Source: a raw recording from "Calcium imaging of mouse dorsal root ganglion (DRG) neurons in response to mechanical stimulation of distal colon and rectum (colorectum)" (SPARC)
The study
The authors image mouse dorsal root ganglia (T12 to S1), ex vivo and still connected to the colorectum, to characterise how colorectal sensory neurons respond to mechanical and chemical stimuli and where they lie. Mechanical stimuli are distension (15 and 60 mmHg) and mucosal shear (20-30 ml/min).

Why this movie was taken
It is one of many routine recordings, not chosen for what it shows. T12 ganglion, male mouse, 17.2 weeks, saline group; the file name indicates mucosal shear, fluid flow along the colorectal lining. VGLUT2 sensory neurons express GCaMP6f (brighter when calcium rises); only a small share of a ganglion's neurons serve the colon. Top: widefield fluorescence, reduced in size. Bottom: same field, aligned, showing each spot's rise over baseline relative to its surroundings (black none, white 4%), lightly smoothed in space and time. It hides field-wide changes; focus shifts, movement or debris can light it up, and rings or crescents are probably dust. 175 frames, 0 to about 35 s, one in 12 kept, so brief events can be missed. Stimulus onset and scale are not recorded.

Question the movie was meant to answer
Do any neurons in this ganglion change their calcium signal during mucosal shear, and if so which, when and for how long?

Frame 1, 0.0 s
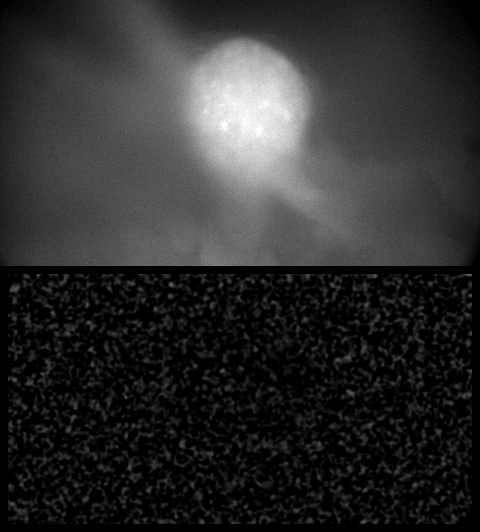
The T12 dorsal root ganglion holds the cell bodies of sensory neurons, each sending one axon branch toward the periphery and another to the spinal cord. Here it is a rounded, GCaMP6f-bright body continuous with paler nerve or root trunks at opposite ends. T12 lies at the upper edge of the sampled range, and colonic afferents in T10-L1 ganglia travel by the splanchnic route [PMC12401814].

In colorectal afferents generally, fluid shear deforms endings in or near the mucosa, opens mechanically gated channels and triggers spikes. When these spikes invade the soma, voltage-gated channels admit calcium, GCaMP6f brightens within a fraction of a second, and the signal returns to baseline within about 1-2 s [PMC6513768] as calcium is cleared. The experiment asks whether any soma here does this. Most neurons should stay silent, since they serve skin, muscle or other viscera.

At the start most of the ganglion appears at rest. A few somata stand out against the diffuse glow of overlapping cells, but steady brightness could reflect high expression, shallow position or raised resting calcium, and does not by itself mean firing. The rise-over-baseline map is mostly weak speckle, but one small spot among the somata already stands above it, about 2% over its quiet level, so one neuron may have been active before recording began.

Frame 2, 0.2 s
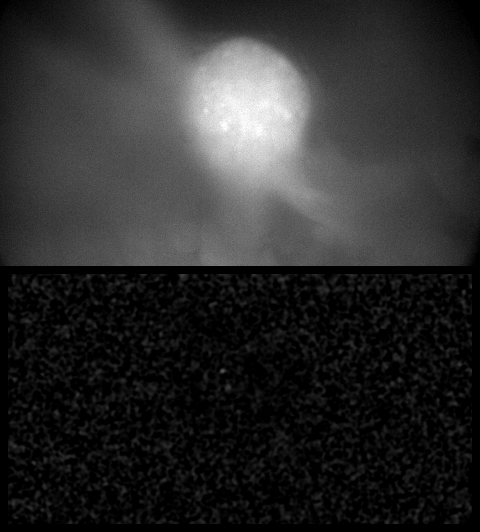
One neuron inside the ganglion is holding a small calcium load left from before the recording, and a second spot close by is doubtful. The stronger spot is compact, already present at 0.0 s, and about 2% above its quiet level in the fluorescence itself, several times the usual fluctuation of a spot in this ganglion. The map shows it more dimly because the comparison with its surroundings and its baseline takes part of the rise away. The weaker spot is only about 0.5% up, within ordinary fluctuation, and lies at the edge of one of the brightest somata, where a slight tissue shift could produce it.

The stronger rise fits calcium from spikes before the recording began, or low ongoing firing, which some sensory neurons show without a stimulus. Smoothing in time links these two frames, so persistence over 0.2 s alone is weak evidence. Nothing yet ties either spot to shear, and the rest of the ganglion shows no local rise above the speckle.

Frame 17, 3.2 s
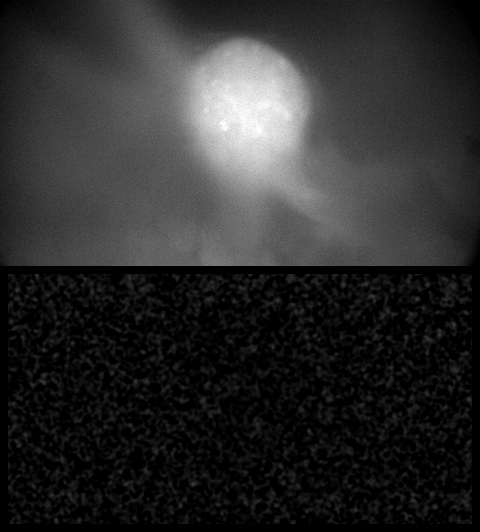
The ganglion settles into quiet over these three seconds, as the one neuron that was raised at the start clears its calcium. Its signal falls from about 2% to roughly 0.5% by 1.0 s, reaches baseline before 2 s and does not return through 3.2 s. That pace matches the 1-2 s that GCaMP6f usually takes to recover in sensory somata [PMC6513768], so the cell probably fired just before the recording began and then stopped. Continuing low-level firing would have kept it raised or brought it back.

This counts as a real calcium decay but not as a response, since the spikes that caused it came before the first frame. The weaker spot at the edge of a bright soma also fades and remains unexplained.

The brightest somata keep their brightness while their rise over baseline stays near zero, so they are not showing new activity. Either shear has not started, or it has not yet driven a detectable response in the neurons visible here; the recording cannot separate these.

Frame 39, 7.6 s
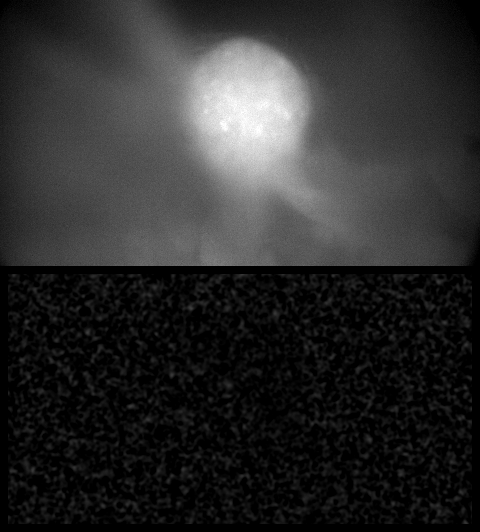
The ganglion stays quiet, apart from a faint spot that may be a small, brief calcium rise at the edge of one of the brightest somata. It appears at about 6.0 s, stays roughly 0.5-0.7% up through 6.8 s, fluctuates and has nearly sunk into the speckle by 7.6 s. It lies where the weaker 0.2 s spot lay, not where the clearly decaying neuron was. Noise is lower over the bright ganglion than outside it and the spot holds its place, so it is a better candidate than scattered speckle, but the rise is only about twice that spot's usual fluctuation.

A rise and decay within about two seconds would fit one or a few spikes invading the soma, with calcium then cleared. The ganglion shifts very slightly from about 7 s, after the spot appears, so that movement did not start it, although a shift or focus change too small to detect still could look the same at a bright edge. No sustained or multi-neuron response to shear is visible.

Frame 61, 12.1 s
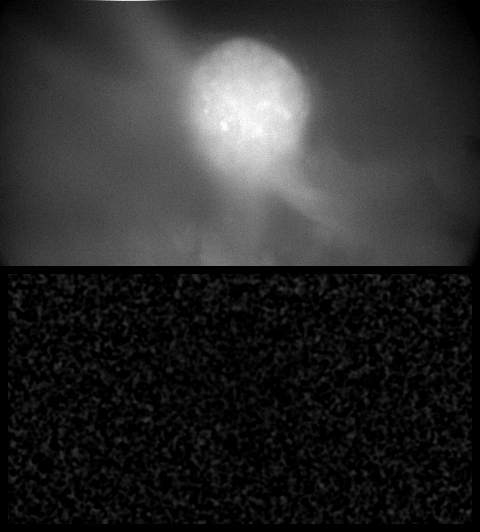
The ganglion stays quiet through 12.1 s, with no soma holding a calcium rise. The candidate beside the brightest somata is lost in the speckle by 8.4 s. A very faint patch lies near the same place at 10.7 s, but it is missing at 9.9 and 11.3 s and barely exceeds the noise, so it does not count as a second firing event. The neuron that was raised at 0.0 s flickers up by about 1% at 11.9-12.1 s, close to the limit of detection, so at most it fired a spike or two there.

The bright somata keep their steady glow with no matching local rise, which argues against any large, lasting calcium entry in them. If shear was already flowing, it was not driving a sustained, detectable response in these visible cells. That would be unsurprising if few or no mucosal afferents lie in this focal plane, but shear may simply not have begun.

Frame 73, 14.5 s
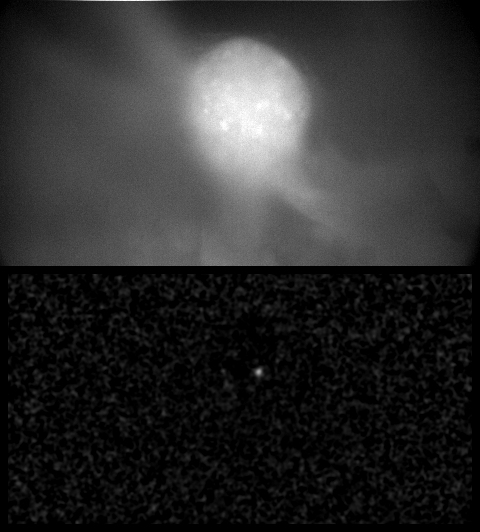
One neuron in the middle of the ganglion, close to the brightest somata, is now loading with calcium: the first convincing activation to begin in this recording. It is not evident at 13.3 s, is faint at 13.7 s, clear at 14.1 s and stronger at 14.5 s, about 3% above its quiet level. The true change in the cell is probably larger, because out-of-focus glow from its neighbours dilutes it.

Single-spike GCaMP6f signals rise quickly and sum when spikes come faster than about one every two seconds [PMC6513768], so a climb over about a second suggests a train of spikes adding calcium faster than the soma clears it, although smoothing in time stretches the rise.

A second neuron, on the other side of the bright somata, starts to rise with it: up about 1% from 13.7 s and nearer 1.5% at 14.5 s, though barely visible in the map. It is the cell that was clearing calcium at 0.0-0.8 s, so it was active before any response seen here.

Both rises are compact and other bright somata show nothing comparable, which argues against tissue movement. Two neurons starting within about half a second among many silent ones fits rare colonic afferents driven by shear, but spontaneous firing is possible without a known onset.

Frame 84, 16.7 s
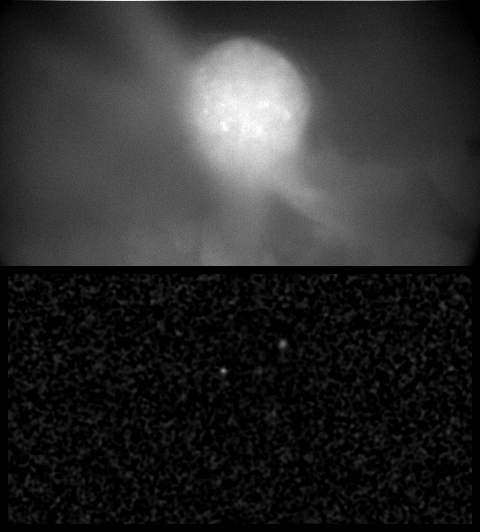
Two neurons step up together while the first has nearly recovered. The central neuron peaks at about 14.5-14.7 s, then falls with a brief shoulder near 15.7 s and is almost in the speckle by 16.3-16.5 s. This decay over nearly 2 s fits a short spike train that tails off, with calcium then pumped out and GCaMP6f releasing it, rather than sustained firing.

The second neuron, across the bright somata from the first, was already rising and sits on a shelf near 2% from 14.7 to 16.3 s, then jumps to about 3.6% at 16.7 s, as if sparse spiking gave way to a stronger burst. It is the same cell that was losing calcium at the start. The third, nearer the ganglion's edge, is not evident at 16.3 s and rises within 0.4 s.

The jump and the third cell's rise coincide to within about 0.2-0.4 s in well-separated cells, which suggests shared peripheral drive, from shear or perhaps a colonic contraction, more than direct coupling; chance remains possible. Three compact spots with different time courses argue against tissue movement. Shear looks plausible, but the missing onset, and the second cell's activity at the start of the recording, leave it unproven.

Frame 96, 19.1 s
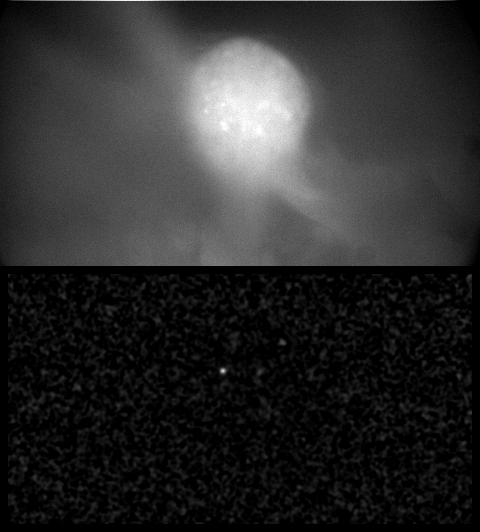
Three neurons now show different firing patterns. The neuron across the bright somata from the first activated cell keeps its calcium raised throughout and climbs from about 3.6% to nearly 5% above its quiet level by 19.1 s. Since GCaMP6f in these somata usually recovers within 1-2 s [PMC6513768], this hold of over 2 s implies continued spiking, like a slowly adapting afferent under steady drive.

The neuron nearer the ganglion's edge instead works in bursts: its calcium peaks at 16.9 s, falls almost to the speckle by 17.7-17.9 s, returns at 18.3 s, peaks near 18.5 s and is fading again at 19.1 s. The central neuron revives from 16.7 s and then holds a low plateau, about 1.3% or 40% of its first peak, probably from sparse spikes.

Repeated, independent rises in fixed, soma-sized places further weaken tissue movement as the cause. All three cells stepped up within about half a second near 16.5 s and then diverged. That fits a shared peripheral drive reaching endings with different thresholds or adaptation, shear or a contraction among them, although spontaneous bursting remains possible.

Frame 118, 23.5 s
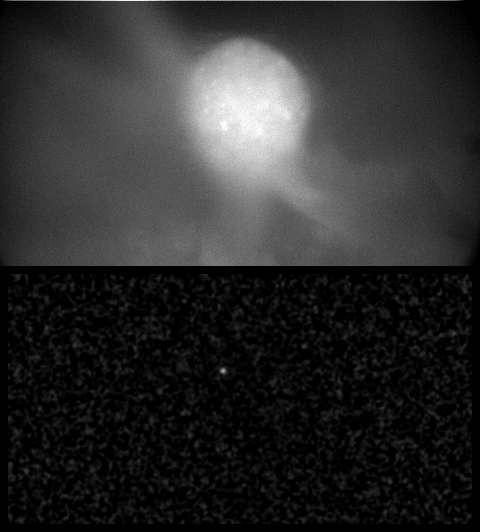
One neuron is still strongly active: the cell across the bright somata from the first responder keeps its calcium raised throughout, now about 7 s after it first brightened clearly. It stays near 5% until about 21.1 s, dips to about 3.8% at 22.3-22.9 s and is edging up again at 23.5 s. Leftover calcium should have drained within a second or two, so it is an unlikely explanation here. Continued spiking that slows and then picks up fits better, although mitochondrial calcium release could also prolong the signal.

The other two cells drop out at different speeds. The neuron near the edge is lost by 19.5-19.9 s with no new burst in the sampled frames. The central one lingers, with a small renewed rise to about 1.3% near 20 s, and fades by about 21.7 s, leaving only a doubtful trace at 22.3-23 s. If shear is still flowing, these probably adapt faster or have higher thresholds; if it has stopped, the persistent cell is firing on its own or as an after-discharge. A faint spot at the ganglion's margin at 23.5 s is too weak to count.

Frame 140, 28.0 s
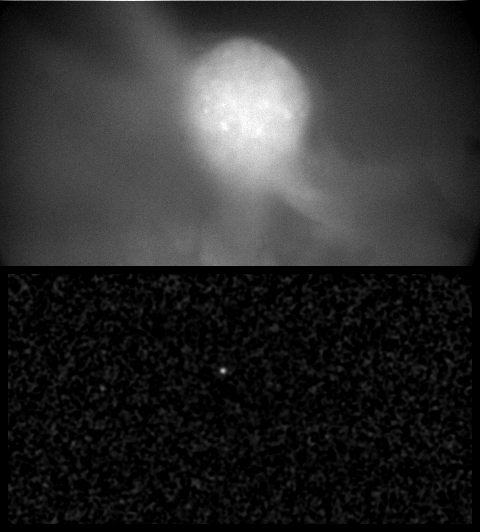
The persistent neuron keeps its calcium raised through 28.0 s, more than 11 s after it first brightened clearly. Its signal no longer declines but swings slowly: up to nearly 5% by 24.7-25 s, down to about 3.9% at 26.6 s and back to nearly 5% by 28.0 s. These swings never approach baseline, so they are not separate bursts; they look like a plateau where calcium entry from continued spikes roughly balances removal by pumps while the firing rate drifts up and down.

A slowly adapting afferent under steady shear would behave this way, but so would a tonically firing or after-discharging cell, and slow mitochondrial release could still help hold the plateau. A lasting tissue shift is less likely, because other bright somata show no matching change.

The central and edge neurons show no return of activity. A faint, diffuse patch at the margin beyond the edge neuron begins to rise at 27.8-28.0 s, to about 1%, in a different place from the spot at 23.5 s, which does not persist. It is too weak and too recent to count as a responder, and a weak spot at 28.0 s lies outside the ganglion.

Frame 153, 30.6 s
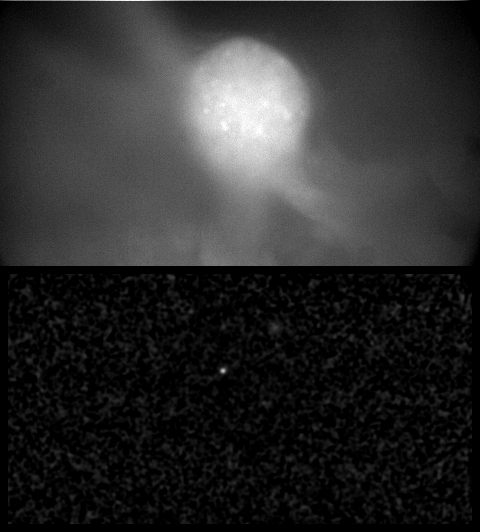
The persistent neuron is still holding its calcium raised about 14 s after it first brightened clearly. Its signal is as strong at 30.6 s as at 28.0 s, and perhaps slightly stronger from 29.4 s. Calcium left over from the earlier burst should be draining away, so continued spiking now looks more likely than slow mitochondrial release alone. A slowly adapting shear afferent and a tonically firing cell both remain possible.

A second area, at the ganglion's margin on the side away from this neuron, may be gaining calcium slowly. A trace of it was already there at 28.0 s. It is somewhat clearer by 29.8 s, and broad and diffuse at 30.6 s, though far below the 4% ceiling. That spread would fit a deeper, out-of-focus neuron firing sparsely. Slight movement at the ganglion's edge could do the same, so it is only a candidate responder. The central neuron stays silent.

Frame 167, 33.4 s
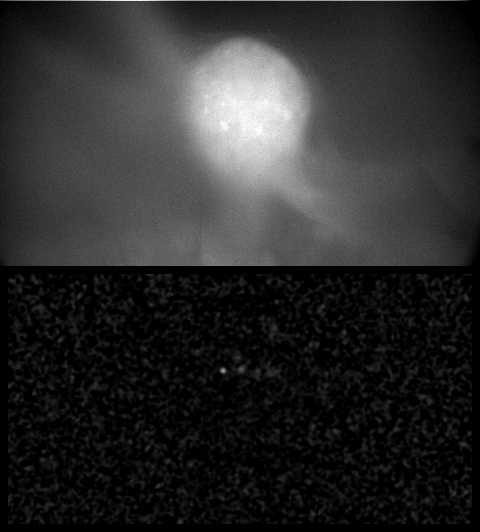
The persistent neuron keeps its calcium raised through 33.4 s, almost 17 s after it first brightened clearly, easing from about 5% to just over 4%. That still fits continued spiking, and the small drop is too slight to show that firing is stopping.

Around it, several neurons begin to gain calcium in sequence. One beside the persistent cell steps up at 32.0-32.2 s and holds about 1.3%. The central neuron, silent since about 23 s, starts to rise at the same time and reaches about 1.5% above its recent low by 33.2 s. A cell between the persistent and central neurons then climbs from 33.2 s, and a weaker patch next to the central neuron appears by 33.4 s. Neurons recruited by a new peripheral drive could do this. The bright somata stay as sharp as before and the ganglion shifts only minutely, so focus or tissue movement is a weaker explanation, although the whole ganglion dims slightly at 31.0-31.6 s, just before, which could mark some disturbance of the tissue or bath.

The candidate at the ganglion's margin stays near 1.3%, slipping to about 1.1% by 33.4 s, so the slow gain seen at 30.6 s has stalled.

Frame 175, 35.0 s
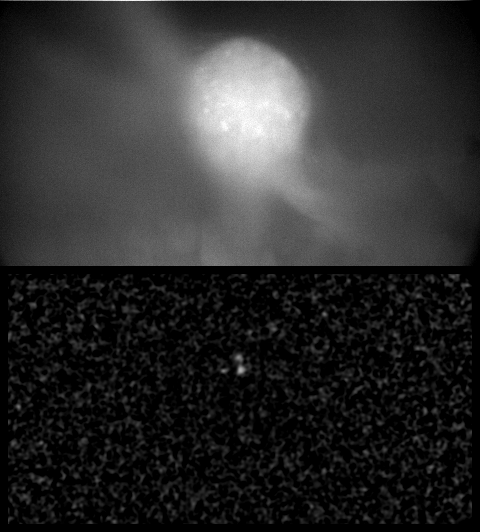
Two neurons beside the persistent cell are now loading strongly with calcium, so they count as late responders. The nearer one climbs from about 1.4% at 33.4 s past 3% by 34.2 s and is still rising at 35.0 s, when it matches the persistent cell. Its neighbour, which had risen first, leaves its low step at about 33.6 s and reaches just over 3% by 34.6 s. Climbs over a second or more that then hold fit spike trains rather than single spikes. The bright somata stay sharp and neighbouring ones show no such gain, so focus or movement is unlikely, though it cannot be wholly excluded.

The weaker patch beside the central neuron peaks near 1.2% at 33.6-34.4 s and fades by 34.8 s, a possible brief transient. The central neuron's own small return is also declining. The margin candidate dips at 33.8 s and recovers from 34.2 s.

The persistent neuron eases to about 3.4% at 35.0 s. Its firing may be slowing; the map exaggerates the drop because it measures the cell against brighter neighbours, and noise is higher in this last frame.

A few neurons therefore did change their calcium, in brief bursts, one plateau of about 18 s and this late recruitment. Without the flow timing, shear remains a plausible but unproven cause.

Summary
In the T12 ganglion, spikes arriving from peripheral endings can admit calcium into sensory somata, where GCaMP6f reports the gain and pumps then remove the calcium. Most visible neurons stayed quiet. One neuron was already about 2% up at 0.0 s and recovered within 2 s; this same cell later became the persistent responder. A faint spot at a bright soma's edge (0.2 s, 6-7.6 s) stayed doubtful. From about 13.5 s a central neuron loaded with calcium, peaked near 14.6 s and almost recovered by 16.5 s, while the persistent cell began to rise beside it. Near 16.5 s the persistent cell jumped, the central one revived and a third, nearer the edge, fired the first of two bursts (peaks 16.9 and 18.5 s). The edge cell dropped out by 19.9 s and the central one by about 21.7 s, but the persistent cell held its calcium 3.4-5.6% up to the end, which suggests continued spiking. From 32 s the central cell weakly returned, and two neurons beside the persistent cell gained over 3%. Flow may have driven some of this, but spontaneous firing would look similar.

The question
Partly answered. Five neurons changed their calcium convincingly: the central one (13.5-16.5 s, weaker to about 21.7 s, slight return from 32 s), the edge one (bursts at 16.9 and 18.5 s), the persistent one (rising from 13.5 s, strong from 16.7 s to 35.0 s) and its two neighbours (from 32.0 and 33.2 s), cut off by the end of the recording. The doubtful early spot, the margin patch from about 28 s and a brief patch at 33.4-34.6 s are not secure. The movie cannot show that shear caused any of this, because flow onset is unknown and one responder was active at the first frame, and neither can it show that these cells serve the colon.

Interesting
1. The central, edge and persistent neurons are also active in this ganglion's other recording in the same focal plane, probably colorectal distension, where the edge cell again fires two bursts just over 1 s apart. Two stronger cells there are silent here, and the late pair is silent there. Cells answering both stimuli would be muscular-mucosal afferents [PMC6513768], but habitual spontaneous bursting could also repeat. Confidence is high for the match, low for its cause. Repeated, timed flow and pressure steps with blank runs would test it.

2. One neuron held a plateau while two others fired briefly, and all three stepped up within half a second near 16.5 s. This could reflect slowly and rapidly adapting afferents sharing one drive, or tonic firing in the first. I am confident of the difference, not its cause. Single-axon recordings during flow would help.

3. The late pair lies beside the persistent neuron. Coupling through satellite glia is possible but unlikely: none of 148 neurons was coupled in 3-month mice, whereas some were at 8 months and beyond [PMC9916822], and this mouse is about 4 months old and in the saline group. A shared peripheral target fits better. Confidence is low. Gap-junction blockers, plus separate blockade of the peripheral nerve, would test it.

4. The clearest responders are not the brightest resting somata, so resting glow may reflect expression or depth more than excitability. Confidence is moderate, because widefield glow blurs cell outlines. A calcium-independent marker, followed by a depolarising high-potassium test, would separate the two.

